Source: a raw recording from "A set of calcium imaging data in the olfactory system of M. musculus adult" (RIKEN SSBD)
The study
In vivo two-photon GCaMP imaging of the adult mouse olfactory system (sensory neuron cell bodies, their axon terminals in glomeruli, mitral/tufted cells), comparing activity during different nasal airflows and during odors at several dilutions.

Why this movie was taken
It is one recording of many, not chosen for what it shows, and may be uneventful. It films olfactory bulb mitral/tufted cells (dendrites in glomeruli, inferred) with amyl acetate 1:100000 under continuous airflow instead of sniff pulses; odor and airflow are inferred from file labels, and the odor itself may be pulsed. A matching recording used periodic airflow, one artificial sniff per 0.6 s. GCaMP variant not recorded. Both panels show the same 509 x 24 µm strip. Top (gray): fluorescence, lightly smoothed. Bottom: dF/F against the 41-46 s mean, blurred 4 µm: black no change, red +30%, yellow +80%, white +150% or more, blue -25%, cyan -50%. 188 frames, 0.106 s apart, each the mean of 3 scans, cover 41.0-60.8 s of 315 s. Stimulus times are not recorded; first of six odor onsets is inferred at about 48 s from sampled trials of the series. Detector offset is not subtracted; no motion or bleaching correction.

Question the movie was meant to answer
Does mitral/tufted fluorescence change around the inferred odor time under continuous airflow, and if so where and when?

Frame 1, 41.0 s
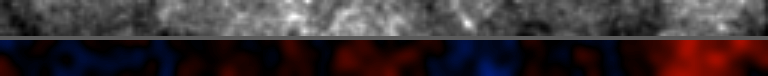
Mitral and tufted cells carry the olfactory bulb's output, and the strip probably crosses their apical dendritic tufts in several glomeruli. In each glomerulus, axons of sensory neurons sharing one odorant receptor release glutamate onto these tufts, while periglomerular and short-axon cells shape the input through inhibition. Depolarisation lets calcium into the dendrites and GCaMP brightens, following spikes and synaptic drive with a lag of tenths of a second or more. Sniffing normally delivers odor in pulses, and airflow alone can excite some sensory neurons mechanically. Steady flow removes that imposed rhythm, so the experiment asks whether dilute amyl acetate still drives these cells, and in which glomeruli.

About 7 s before the inferred odor onset, the cells are not uniformly quiet. Dendrites near one end of the strip sit about 15% above their 41-46 s mean, up to 20% in spots, across some 70 µm, about the width of a glomerulus. Their coherence suggests shared ongoing activity, perhaps from airflow, spontaneous input or bulbar circuits, although tissue movement could contribute. Elsewhere, weak patches above and below the mean are close to noise, and a slight dip midway along cannot be read as inhibition from one frame. Resting brightness reflects GCaMP expression and dendrite density as well as calcium.

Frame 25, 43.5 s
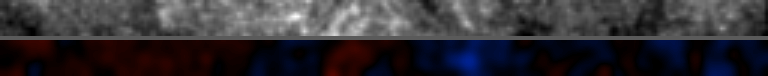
Before the inferred odor time, the mitral/tufted dendrites appear to fluctuate in brief, local episodes rather than one sustained state. The raised activity at the end of the strip falters at 41.2 s, returns to about 13% by 41.4 s and is gone by 41.7 s. A second patch about 50 µm wide, where the earlier dip lay, rises some 13-17% at 41.4-41.5 s, reaching about 30% along a thin oblique process, and has also fallen by 41.7 s, so that dip was not lasting inhibition. A neighbouring central patch rises about 9% near 42.3 s.

These glomerulus-sized patches rise at different times, which fits separate bouts of input or dendritic firing shared by the cells of each glomerulus. Airflow, spontaneous receptor-neuron activity or bulbar circuits could drive them. The tissue shifts sideways by only a fraction of a micrometre, so sliding of bright structures does not explain the patches; small focus changes are not excluded.

At 43.1 s the signal sits some 8-9% low across almost 200 µm, then recovers by 43.5 s. Meanwhile the oblique-process patch and the dendrites beyond it rise 7-10% at 43.2 s, so the lull is shared by part of the strip only. Because the baseline mean includes the active bouts, lost excitation may explain it as well as inhibition. An odor response must stand out from these fluctuations.

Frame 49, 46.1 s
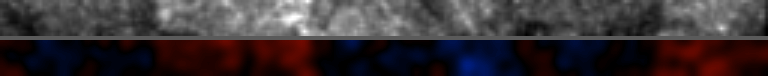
The mitral/tufted dendrites keep firing in brief bouts that switch between neighbouring groups before the inferred odor time. Near 44.0 s a central stretch of about 120 µm rises in sequence: the group holding the thin oblique process, probably a dendrite, averages +18% at 43.9 s and fades as the half beside it reaches +12-14% at 44.0-44.1 s. Both are near baseline at 44.4 s, and the process side fires again, to about +14%, at 44.6 s. The adjacent 100 µm or so rises about 10% at 44.7 s, dips 5-10% at 45.2-45.4 s as the end group has a brief 9% rise, and is up again with that group, by 6-8%, at 46.1 s.

The active zones stop at the same borders each time, some matching steps in resting fluorescence. This strengthens the glomerular reading: sister cells probably share input and couple through their tufts. Fairly even brightening within such borders is hard to explain by movement. The central stretch may hold two glomeruli, since its two sides peak at different moments and only the oblique-process side is low at 45.7 and 46.1 s.

Changing partners argue against one common rhythm; alternation alone does not demonstrate lateral inhibition. Nothing here yet indicates odor.

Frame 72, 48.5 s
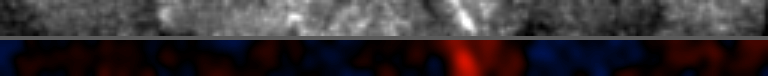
The dendrites around the oblique process are finishing a bout at 48.5 s, just after the inferred odor onset, but this is not a clear odor response. The group climbs from near baseline at 48.1 s to +10% at 48.3 s and about +17% at 48.4 s across some 50 µm, then slips to +12%, with the process itself still near +25%. Calcium has probably entered this dendrite and neighbouring tuft branches as they depolarised. The brightening has no matching dark flank and the surrounding structure does not shift, which argues against sideways movement; a focus change remains possible.

The same group had risen by about 10% at 46.8-46.9 s and was below its mean by 47.1 s, and its bouts at 41.5 and 43.9 s were as large as this one. Its timing near the odor could therefore be chance.

The end group also fires clearly at 46.2 s, averaging +20% with spots near +30%, its strongest bout so far, and is quiet by 46.5 s. The central half beside the process rises about 13% at 47.6 s, whereas at 46.9 s it was low while the process side was up, strengthening the case for two glomeruli. At 48.1 s the whole strip was near baseline.

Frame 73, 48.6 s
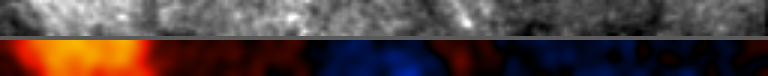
The mitral/tufted dendrites at the end of the strip farther from the oblique process have abruptly become active together, about 0.6 s after the inferred odor onset. Near baseline at 48.5 s, and quiet in every earlier frame, this roughly 80-90 µm group now averages about +50%, with parts above 60%, the strongest rise so far. Its nearly even brightening stops at a border already visible as a step in resting fluorescence, so one glomerulus's tufts probably received a synchronous volley from its sensory neurons, amplified by coupling among sister cells. Amyl acetate could be the trigger, but one frame cannot separate it from a large spontaneous bout. A focus jump is unlikely, because the tissue beside it barely changes.

The oblique-process group has not persisted: it has dropped from about +17% to +4% over 0.2 s, weakening the odor reading there. That pace suits a brief burst read by a fast GCaMP, such as GCaMP6f, whose half-decay in one mouse line is about 140 ms in cortical cells [PMC4177405]. The central dendrites beside it dip about 7%, which may be the start of lateral inhibition, but similar dips preceded the inferred odor time.

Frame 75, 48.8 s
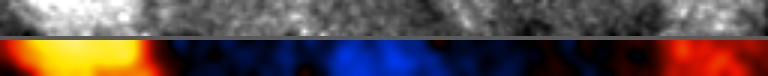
The mitral/tufted dendrites now behave like an odor-driven population: one glomerulus-sized group keeps its activity and a second joins it. The first end group climbs from about +50% to +75% by 48.7 s and stays there at 48.8 s, with its brightest parts nearly doubled. Its persistence over three frames, inside an unchanged border, makes a momentary focus jump unlikely and favors continued calcium entry during firing.

At the opposite end, a group about 65 µm wide is near baseline at 48.6 s, rises about 6% at 48.7 s and reaches about +26% at 48.8 s, with spots near +40%. A lag of 0.1-0.2 s could reflect weaker or slower receptor input to that glomerulus. In the matching recording with sniff-like airflow, the same two groups also fire, in the same order and within about 0.1 s of these times. Chance bouts would not repeat that way, so amyl acetate is the probable cause, although no blank-air trial is available here.

The central group deepens from -7% to about -17%, its lowest so far. Dimming as the ends brighten fits lateral inhibition by short-axon or other interneurons silencing ongoing firing, but withdrawn excitation would look alike.

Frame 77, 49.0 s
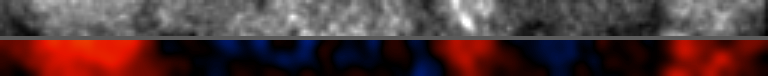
The mitral/tufted dendrites of the strongest end group are ending a first volley. They slip from about +75% to +53% at 48.9 s, then to +25% at 49.0 s. Input or firing has probably stopped, letting calcium be cleared. The fractional loss grows from one step to the next, which suggests that firing tapered before it ended.

The opposite end group holds near +26% at 48.9 s, then also falls, to about +15%. Both glomeruli may therefore share a pause in odor or receptor input, the opposite one following slightly later and losing less.

The central dendrites recover from about -17% to near baseline, mostly after 48.9 s, as the strong group fades. That timing fits release from lateral inhibition, though returning excitation remains possible. The oblique process and its neighbours rise again, to about +10-13%, starting at 48.9 s, before that recovery. Their bout resembles those seen before the odor time, so it need not belong to the odor response.

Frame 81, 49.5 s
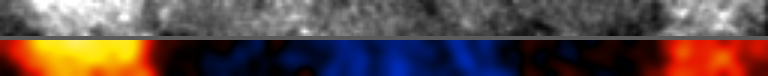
The mitral/tufted dendrites of the strongest end group fire a second volley, so the drop at 49.0 s was a pause rather than the end of their response. Still about +23% at 49.2 s, they jump to +62% at 49.3 s, peak near +77% at 49.4 s and are at +67% by 49.5 s, inside the same border. Calcium re-entering before the first load had cleared suggests repeated bursts on maintained drive. The two volleys are about 0.6 s apart, the artificial-sniff interval of the matching recording, where this group fires two volleys at nearly the same moments. Pulsed odor delivery is therefore a good candidate; intrinsic bursting or residual breathing remain possible.

The opposite group never returns to baseline; it stays at 15-19% through 49.4 s, then doubles to about +32% at 49.5 s. Two persistently raised glomeruli strengthen the odor reading.

The central dendrites again dim after the strong group rises, from slightly above baseline at 49.3 s to about -11% at 49.5 s, a second instance compatible with lateral inhibition. The oblique process's group goes from +13% at 49.0 s to -10% at 49.4 s, beginning before that jump, so this inhibition cannot explain its initial fall; its own bout had probably just ended.

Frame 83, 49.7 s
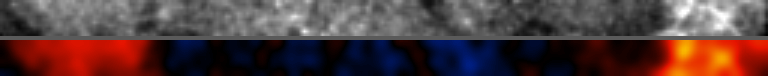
The mitral/tufted dendrites of the strongest end group finish their second volley while the opposite glomerulus becomes more active. The first group drops from +67% to about +42% at 49.6 s and +21% at 49.7 s, roughly 0.6 s after its previous fall. This repetition supports bursting with pauses, perhaps paced by pulsed odor, breathing or intrinsic circuits; two cycles cannot establish a rhythm. Halving in about 0.1 s is fast for calcium clearance and GCaMP unbinding, but these same dendrites follow the 0.6 s sniff cycle in the matching recording, so the indicator can probably keep up.

The opposite group climbs to about +40%, with spots near +65% in its brightest branches, probably from continuing input and calcium build-up. It peaks as the strong group fades, so the two do not follow one synchronous drive, and its persistence since 48.8 s makes it a good candidate for an odor response.

The central dendrites recover only partly, to about -3%, and remain some 6% low near the oblique process. If lateral inhibition causes this dip, it outlasts the volley or also comes from elsewhere.

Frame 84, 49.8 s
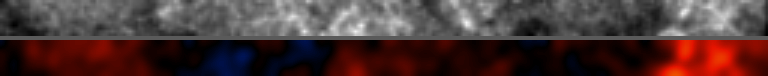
The mitral/tufted dendrites at both ends are losing calcium signal while the central dendrites recover. The strongest end group falls again, from about +21% to near +10%, across its whole width. It has roughly halved at each of the last two steps, so the drops are getting smaller, as expected if calcium entry has stopped and the load is being cleared. The pace would need a fast GCaMP variant.

The opposite glomerulus falls for the first time since its climb, from about +41% to +24%. It remains the most active group, but losing some 40% of its signal in one step suggests that its input or firing has dropped sharply. With both ends falling together, the odor drive to the two glomeruli may be waning.

The central dendrites go from about -3% to +7%, and the oblique process's side from -6% to +4%. This is a second recovery after the strong group quiets, compatible with release from lateral inhibition. However, a patch about 5% low persists nearer that strong group.

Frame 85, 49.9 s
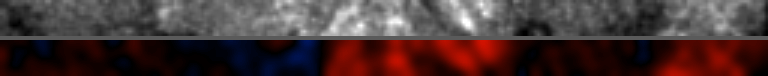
The central mitral/tufted dendrites fire a new bout just as both end groups quiet. Within 0.1 s they go from +4-7% to about +15%, with branches at 25%, across some 120 µm, including the oblique process and the branches on either side. They pass baseline rather than merely regaining it, so release from lateral inhibition alone is not enough; fresh excitation or rebound firing probably adds calcium. The same stretch rose similarly near 44.0 s, so this need not be odor-driven.

The neighbouring group toward the strongest end does not join: it stays at or about 5% below baseline, with a sharp border against the active dendrites. That border suggests a separate glomerulus with its own input, and argues against a focus shift across the whole strip.

The opposite glomerulus falls again, from about +24% to +12%, so its drive is probably weakening, about a second after its response began.

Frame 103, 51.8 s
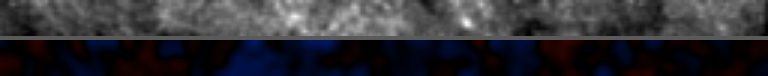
The odor-time activity fades and the mitral/tufted dendrites return to brief, local bouts. The strongest end group stays near baseline, without the third volley expected near 50.0 s from the earlier 0.6 s spacing, so its response, if odor-driven, was limited to about 1.2 s.

The opposite glomerulus lasts longer. It falls to about +7% at 50.0 s, recovers to +17% at 50.3-50.4 s and reaches baseline only at 50.8 s, so it has been raised almost continuously for about 2 s, far longer than its earlier bouts of 0.3 s or less. It rebounds to about 12% at 51.1-51.3 s and is quiet again by 51.8 s. Continued or slowly ending receptor input could explain this tail; the rebound could equally be spontaneous.

The process side loses its bout by 50.0 s and the other central half by 50.2 s. That half then sits some 13% low at 50.5 and 51.0 s before recovering. Because the strongest end group is quiet throughout, its firing is not needed for such dips; inhibition following their own bout or a pause in tonic input is as likely. At 50.5 s that low stops at an oblique border beside the process, whose own side dips separately at 51.5 s, further supporting two glomeruli.

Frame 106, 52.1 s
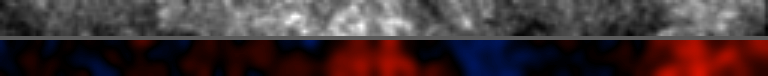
The mitral/tufted dendrites start two new bouts together, about 4 s after the inferred odor onset. Between 52.0 and 52.1 s the opposite end glomerulus goes from near baseline to about +16%, inside its usual border, and the half of the central stretch away from the oblique process rises to about +12%, up to 20% in places, across some 60 µm. Calcium has probably entered both tufts on near-simultaneous bursts. The active zones are separated by quiet tissue, so coincidence or shared input could explain the timing.

The oblique process and its neighbours do the reverse: modestly raised at 51.9 s, they fade and are about 5% low by 52.1 s. This opposite behaviour strengthens the case for two central glomeruli. Lateral inhibition may deepen the dip, but the fall began before the visible rises.

The strongest end group stays near baseline. The opposite glomerulus's bout is now less than half its odor-time peak, like its spontaneous ones, with no clear link to odor.

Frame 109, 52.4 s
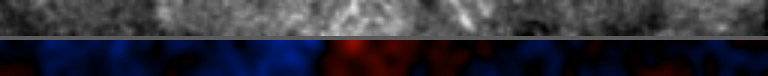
The two mitral/tufted bouts that began together end at different rates, so their shared onset was probably coincidence or a brief common trigger rather than one sustained drive. The opposite end glomerulus falls from about +16% to near baseline over 0.2-0.3 s, as expected if firing stopped and calcium was cleared. The central half away from the oblique process holds at 12-13% through 52.2 s and is still about +6% at 52.4 s, so firing there probably lasted longer. A focus shift common to both zones fits this poorly.

The process side climbs from its dip to about +8% at 52.3 s, then fades, lagging its neighbour and again behaving like a separate glomerulus.

The adjacent 100 µm group goes from about 4% raised at 52.2 s to 5% low, deepest, near -12%, against the central border. Lateral inhibition is possible, but the quiet strongest end group also dips slightly, so a broader lull or lost tonic input could contribute. No odor-locked pattern appears.

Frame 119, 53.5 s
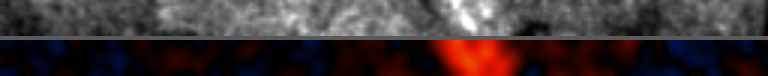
The mitral/tufted dendrites around the oblique process fire a sharp new bout, their strongest yet. After a dip of about 10% at 52.6 s and a faint rise at 53.0 s, this group is slightly low at 53.3 s, near baseline at 53.4 s, then about +29% by 53.5 s, with branches at 40%. Both the process and the branches beside it brighten across some 45-55 µm, with clear borders and no dark flank, so calcium has probably entered one glomerulus's tufts on a shared burst.

The other central half loses its bout by 52.6 s, sits some 7-8% low near 52.8-53.0 s, then rises about 10% at 53.4 s and is back near baseline when the process side fires. Its small rise comes just before the larger one next door, so it shows no lasting suppression of, or by, that neighbour.

The dendrites between the process and the opposite end rise weakly, by 4-6%, at 53.2-53.3 s while that end dips 5-7%. The strongest end group stays quiet. The process side also fired on its own, though less strongly, at 43.9 s, before the inferred odor time, so this bout fits ongoing activity better than an odor response.

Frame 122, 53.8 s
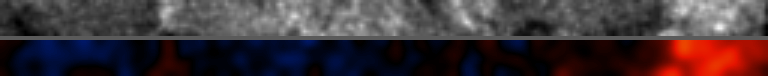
The mitral/tufted dendrites switch activity from the oblique-process glomerulus to the opposite end glomerulus, much as in earlier bouts. The process and its neighbouring branches fall from about +29% to +20% at 53.6 s, +4% at 53.7 s and baseline at 53.8 s. Their firing has probably stopped; losing nearly all the signal in 0.2 s needs a fast indicator, like the earlier quick falls.

The opposite end glomerulus starts rising weakly by 53.6-53.7 s and reaches about +27% at 53.8 s, with spots near +40%, inside its usual border. Calcium has probably entered its tufts on a shared burst, about two-thirds as large as the peak it reached around the odor time. Dendrites between the two stay near baseline, so activity does not visibly spread from one to the other.

The strongest end group sits only about 3-4% low, and has done since before the main rise opposite, so that burst cannot explain it. Nearly 6 s after the inferred onset, these separate bouts show no clear odor locking.

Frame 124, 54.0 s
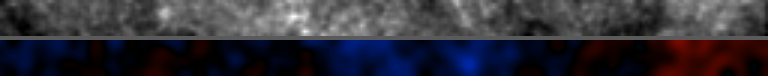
The opposite end glomerulus ends its bout almost as quickly as it began. Its mitral/tufted dendrites drop from about +27% to +19% at 53.9 s and +7% at 54.0 s across the whole tuft. The second step takes a larger share than the first, which suggests that firing tapered for about 0.1 s before it stopped and calcium was cleared. By that measure, this glomerulus's slower decline after 49.8 s probably reflected continued firing.

The dendrites around the oblique process fall past baseline to about -6% at 53.9 s and -8% at 54.0 s, when the other central half joins them at -7%. The low begins on the process side, where a bout has just ended, so post-burst inhibition or lost tonic input is plausible. Because it deepens as the opposite glomerulus quiets, ongoing lateral inhibition from there fits less well, though delayed inhibition could contribute.

The strongest end group dips to about -6% at 53.9 s and returns to -2%, too small a change to interpret. No group shows a sustained response here.

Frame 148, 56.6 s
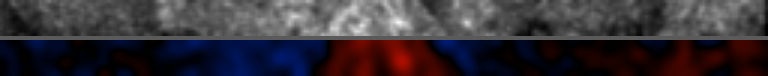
The mitral/tufted dendrites pass through a lull broken by bouts at the opposite end, then the central half away from the oblique process fires twice. The opposite glomerulus is back at baseline at 54.1 s, rises separately to about +12% at 54.3 s, falls again, and fires to about +17% at 55.0 s, so it keeps bursting on its own. By 54.9 s most of the rest sits about 5% low and the process side 10% low, probably from reduced tonic input or inhibition.

At 55.3-55.4 s both central halves rise, the half away from the process to about +22% and the process side to +12%, and dendrites toward the opposite end rise weakly. By 55.7 s only the half away from the process stays up, at +12%, while the process side has dropped to about -9%. That half is near baseline at 56.1 s and up 11-14% again at 56.5-56.6 s, within the same 60-70 µm border, so one glomerulus's tufts probably received a second burst. The neighbours on both sides are 3-5% low then, compatible with lateral inhibition, although similar dips preceded these bouts.

These separate bouts, over 7 s after the inferred onset, still suggest ongoing activity.

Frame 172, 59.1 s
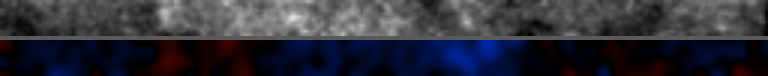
The mitral/tufted dendrites share a bout across several glomeruli, then fall quiet. The central half away from the process first holds its burst, at about +16%, until 56.8 s, then drops to about -7% by 57.0-57.1 s. The opposite end glomerulus has small separate rises of about 8-12% at 57.2-57.4, 57.8-57.9 and 58.3 s, probably repeated brief firing, while the strongest end group stays at or slightly below baseline.

The process side is 8-12% low at 57.2-57.4 s and 5-8% low at 57.7-57.8 s, sometimes with weakly active dendrites on both sides, as lateral inhibition would predict. Yet at 58.3 s it fires to about +16% while its partner, up 13% at 58.2 s, is still raised and the dendrites on the other side are up 6-8%. Any such inhibition is therefore not a fixed block; common excitation could explain this wide overlap.

By 58.7 s the bout is over. At 58.9 s the central half away from the process is about 11% low, and by 59.1 s the process side is 10% low. As at 54.0 s, the lows follow the groups' own bouts, favouring post-burst inhibition or lost tonic input. Some 11 s after the inferred onset, nothing looks odor-locked.

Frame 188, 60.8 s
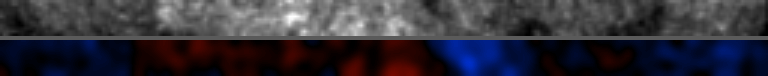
The mitral/tufted dendrites keep alternating between glomeruli until the clip ends, nearly 13 s after the inferred onset. The two central halves trade places: the half away from the oblique process is up about 5% at 59.4 s while the process side is 5% low, then by 59.6 s the process side is up 8%, near 18% on the process, and its partner about 5% low. By 60.7-60.8 s they have reversed again, the partner reaching +11% as the process side falls to -11%. Reciprocal lateral inhibition could explain such moments. Over the whole clip, however, the two halves' signals are almost uncorrelated, and they have also fired together, so independent drive is the simpler reading.

The dendrites between the process and the opposite end are the only ones raised, by about 5%, at 60.3 s, behaving like a separate glomerulus. The opposite end fires to about +11% at 59.7 s and +8% at 60.5 s, and is slightly low at 60.8 s.

The strongest end group stays quiet. Its paired volleys at 48.6-49.6 s, with the long rise of the opposite end, remain the candidate odor response; confirming it needs the later onsets.

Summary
Mitral and tufted cells receive sensory-neuron glutamate through dendritic tufts in glomeruli, where interneurons shape their firing; GCaMP reports the resulting calcium. Here the dendrites divide into about six zones with stable borders, probably glomeruli, although anatomy was inferred. Before the inferred odor time most already fire brief, separate bouts, averaging 10-20%: the oblique-process group at 41.5 and 43.9 s, the center beside it near 44.1 s, an end group at 46.2 s. Soon after it, the previously silent strongest end group fires two volleys, to about +75% at 48.7-48.8 s and again at 49.4 s. The opposite end rises from 48.7 s, peaks near +40% at 49.7 s and stays raised for about 2 s, while the center dips to -17%. By 49.9 s the strongest group is quiet and the center fires. Local bouts then continue to the end, including the oblique-process group at 53.5 s (+29%) and a multi-glomerular bout near 58.3 s. The tissue moves sideways by less than about 0.6 µm and neighbouring zones vary independently, so movement explains little; small focus changes are not excluded.

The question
Yes, and odor is the probable cause. Fluorescence changes most in the strongest end group, near baseline at 48.5 s, +51% at 48.6 s, about +75% at 48.8 s, and again at 49.3-49.5 s. It never exceeds 5% before this or 4% after 50 s. The opposite end is raised from 48.8 to 50.6 s, reaching +41%; its other bouts last 0.3 s or less and peak at +27%. The center dips as the ends fire. In the matching recording with periodic airflow, the same two groups fire within about 0.1 s of these times, and the center loses its sniff-by-sniff rises meanwhile. So the response is transient and confined to particular glomeruli. It remains one trial per airflow, with an inferred onset and no blank-air control. The undeducted detector offset means true percentages may be larger.

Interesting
1. The strongest end group fires twice, about 0.6 s apart, without imposed sniff pulses. That equals the artificial-sniff interval, and its two volleys in the matching recording come at nearly the same moments, so odor may have been pulsed. Intrinsic bursting or breathing could also pace it. I am sure of the two volleys, unsure of their cause. Record odor concentration and respiration, then compare all six onsets and blank trials.

2. The center dips as the end groups respond, in both airflow conditions, which could be odor-evoked lateral inhibition or withdrawn excitation. By contrast, the alternation of the two central halves is weak evidence for reciprocal inhibition: their signals are nearly uncorrelated (r about 0.1), and they fired together at 55.4 and 58.3 s. Confidence is good for separate glomeruli, moderate for the odor-linked dip, low for mechanism. Silence short-axon or periglomerular cells and repeat.

3. Bouts often vanish within 0.2-0.3 s, nearly halving per 0.1 s at 49.6-49.8 s. In the matching recording the same dendrites rise and fall with each 0.6 s sniff, so a fast indicator is more likely than focus shifts; GCaMP6f in one mouse line has a half-decay of 140 ± 70 ms in cortical cells [PMC4177405]. Confidence is moderate. Identify the GCaMP variant, and image with a calcium-insensitive red marker.

